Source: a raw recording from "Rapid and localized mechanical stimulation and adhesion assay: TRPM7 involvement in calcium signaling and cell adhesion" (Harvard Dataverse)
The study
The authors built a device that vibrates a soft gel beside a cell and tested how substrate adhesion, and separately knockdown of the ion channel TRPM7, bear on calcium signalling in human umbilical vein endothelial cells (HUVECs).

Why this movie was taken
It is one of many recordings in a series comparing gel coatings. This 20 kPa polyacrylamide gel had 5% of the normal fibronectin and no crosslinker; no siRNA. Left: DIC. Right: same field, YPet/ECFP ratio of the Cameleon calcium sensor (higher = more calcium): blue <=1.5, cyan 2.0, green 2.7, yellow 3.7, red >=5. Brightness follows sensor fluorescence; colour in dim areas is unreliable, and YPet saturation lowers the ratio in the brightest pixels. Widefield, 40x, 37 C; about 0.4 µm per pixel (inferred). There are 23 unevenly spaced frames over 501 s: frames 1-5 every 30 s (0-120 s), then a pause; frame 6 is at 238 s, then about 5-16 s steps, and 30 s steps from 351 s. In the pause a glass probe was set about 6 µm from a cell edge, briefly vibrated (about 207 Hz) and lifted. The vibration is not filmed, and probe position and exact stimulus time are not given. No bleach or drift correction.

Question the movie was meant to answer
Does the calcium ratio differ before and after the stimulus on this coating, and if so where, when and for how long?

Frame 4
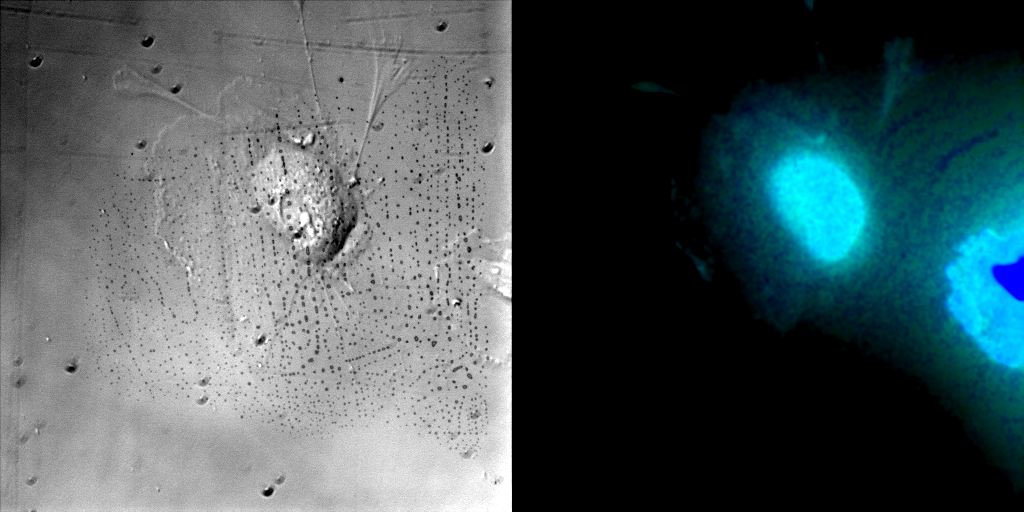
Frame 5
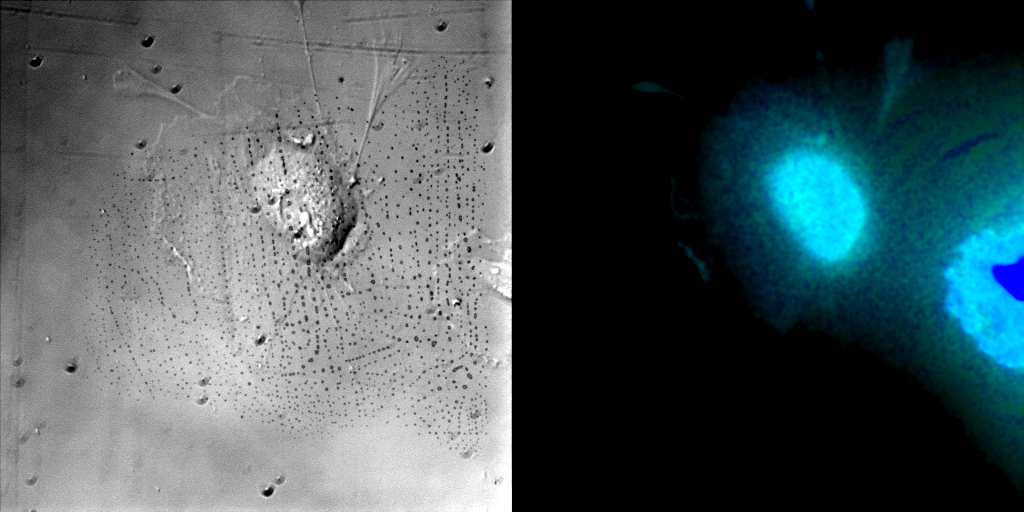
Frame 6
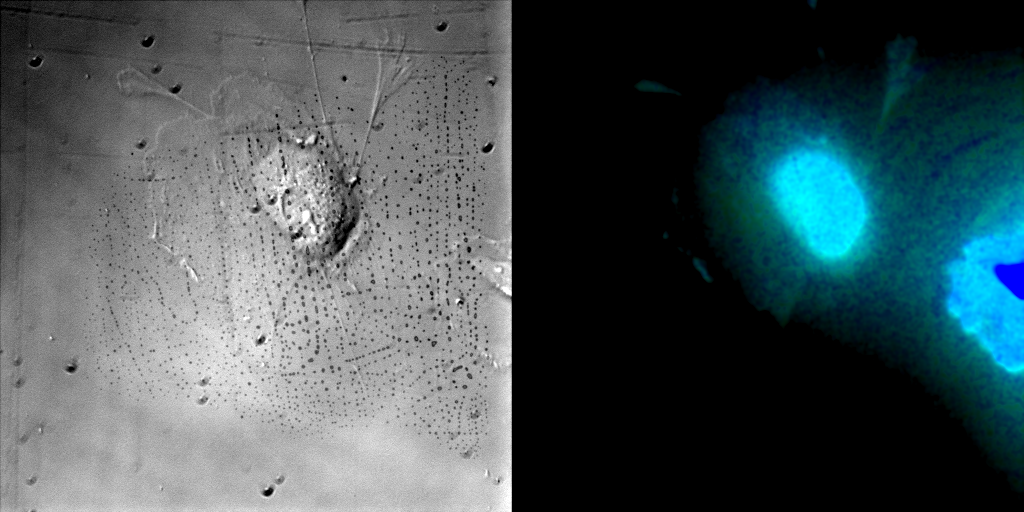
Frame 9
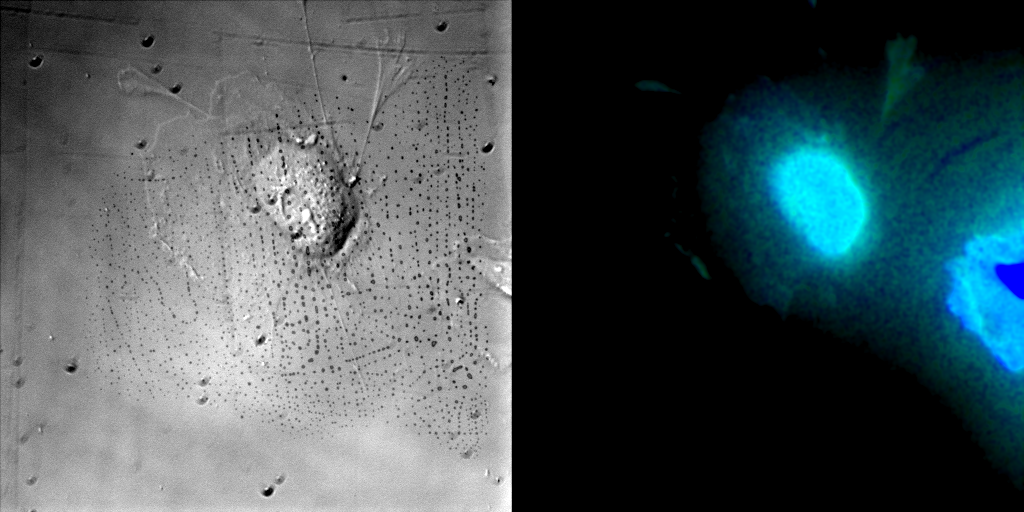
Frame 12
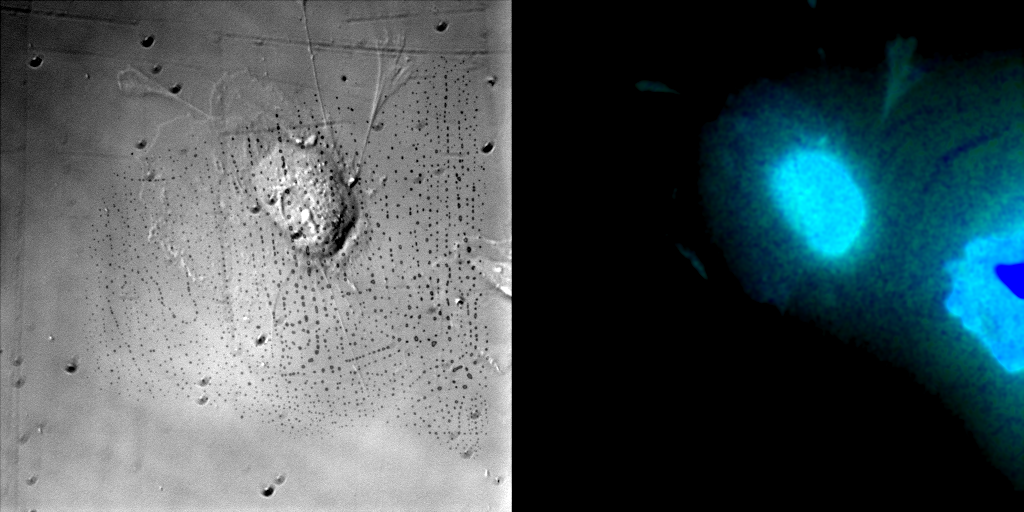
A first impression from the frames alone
Delayed rise in a process on the opposite side of a body that does not respond. Seen: this process rises after the lamella, first near the body (frame 7) and then in its fan (frames 8-9), and clears later than the lamella. The body between the two regions stays near 1.96. Inference: calcium or a messenger such as IP3 may have passed under or around the body in a thin cortical layer hidden by the body's bright bulk signal. Alternatively, the process may have its own channels and adhesions and have been pulled separately through the gel. The base-to-tip order fits spread from the body side, but rests on a few dim points.

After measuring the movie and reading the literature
Delayed calcium rise runs outward along far process
In one blood-vessel cell, after the gel beside it was shaken, the calcium signal rose in the left flange and then moved outward from base to tip along one thin process on the other side, while glare from the thick cell body hid whatever happened in between.

What cannot be tested comes first: whether anything crossed the cell body. Most body pixels are at display maximum, the probe position is unlogged, and no inhibitor or confocal image exists.

What is seen is one event: one process, in one cell, after one stimulus. In this HUVEC on weakly coated gel, the thin flange left of the rounded body is already raised in the first frame after vibration (2.07 against 1.88) and is back to baseline about 28 s later. A fan-tipped process on the other side rises later: slightly at its base in frame 6, clearly in frame 7, with the fan at baseline in frame 6, nearly so in frame 7, and jumping in frame 8. Response centres move outward from 252 to 262 s; the slope survives correction for channel misalignment, and a simultaneous rise never matched it in 5,000 simulations. This was the reader's refutation test. The front is not perfectly clean: the fan reaches its maximum one frame before the segments just below it. The mean 8% rise exceeds all 648 equally dim control boxes (maximum 3.0%). An equally faint process tip at upper left changed brightness but not ratio, so dimness and focus do not produce the effect; it also means only 1 of 2 judgeable processes responded.

The "body that does not respond" is not established. The flange's own signal shrinks from 13% to nothing as body light increases, and a process-like layer over the body would change its ratio by 2% or less. A flat body trace is expected either way.

How the base of the process was activated is open. Passive spread of calcium from the flange is disfavoured: the path of about 80 um would need over a minute at usual buffered rates. A fast messenger such as IP3, or regenerative release, could do it, and the same laboratory showed that whole-cell HUVEC responses to such vibration need PLC, IP3 and ER release (PMC3203865). Separate mechanical activation near the base, followed by outward spread, is almost as likely; the early rise at frame 6 and the silent second process favour it. I put these at about 45% and 40%. Within the process itself the pace, about 2-3 um/s, is ordinary for diffusion.

Of 5 other movies, 0 showed a separate delayed far region; only 2 responded clearly and none had this shape. The source paper measures one region near the probe and describes weaker response farther away; I found no mention of this event. What remains as new is the timing within one process of one cell: a modest instance of known subcellular spread, with a caution that thick bodies mask small responses.

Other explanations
1. Separate activation near the process base by gel or cytoskeletal pulling, then spread outward (about 40%, nearly equal to the preferred source). FOR: base already up at frame 6; a separate focus; another process silent; calcium diffusion from the lamella too slow. AGAINST: it lies beyond the body, roughly 70 um from the lamella centre (inferred scale), and the paper describes falling strain with distance; probe position unlogged. Pulling the whole process open at once is disfavoured: the simultaneous model fails and the fan is at baseline in frame 6 and near it in frame 7.
2. A thin cortical or ER-tunnelled signal with the bulk body truly at rest (about 10%, a special case of the routes above). FOR: flat body ratio. AGAINST: indistinguishable from dilution and clipping here.
3. Artefact (<4%). Channel misregistration is real: opposite body-rim changes that flip between frames 6-7 and 8-9 and again at frame 10, and are strong at frame 13. It explained at most 34% of the base bin's null variation and <=14% elsewhere, and correcting it left the order intact. The rise spans core and both sides (+9, +12, +2 to +4.5% at frames 7-8). Focus: brightened upper-left tip kept its ratio.
4. Process belongs to another cell (few %). DIC shows it joining this body; haze beside the fan stays at 1.92-1.94 (pre 1.960).

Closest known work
Nearest: PMC3203865 (opened, passages), same group, similar vibration, same type of sensor, HUVECs. Same: responses can reach the far side of the cell, needing influx, PLC/IP3, ER release and actomyosin. Differs: it scores three coarse bands; passages read show no delayed base-to-tip rise in one process. That timing, in one process of one cell, is all that is left as new.
PMC3531288 (opened, passages): mechanically started waves between endothelial cells, about 17 um/s; not within a process.
PMC6060099 (opened, passages): TIRF-visible cortical calcium tunnelling in HeLa; resembles the hidden-layer idea, different stimulus and cell.
PMC4337650 (abstract only): laser-tweezer force evokes ER release in MSCs.
PMC4422584 (opened, passages): source paper.
Nine searches found no direct match; limited search.

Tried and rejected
Drift: <=0.1 px. Dim-pixel noise: box null. Neighbour haze: flat. Misregistration: real at body rims, regressed out, order survives. Simultaneous rise along process: rejected. Passive buffered-calcium diffusion across the body, which I favoured at first: too slow. Route around the rim: inconclusive. Base ratio after local background subtraction: unstable, discarded. Thread fragments at top: too few, noisy pixels; one isolated high frame. Automatic second-region search also flags small patches in weak responders and at the neighbour's edge in this movie, so its negatives count only for large coherent regions.
Processing: smoothing (sigma 1.5 px), per-frame background subtraction, hue clipping at 1.5 and my brightness weighting can blur or shrink changes and dim-edge values. They do not naturally yield an ordered 10 s rise absent from equally dim boxes, but display clipping does produce the flat body. Raw channels were not available.

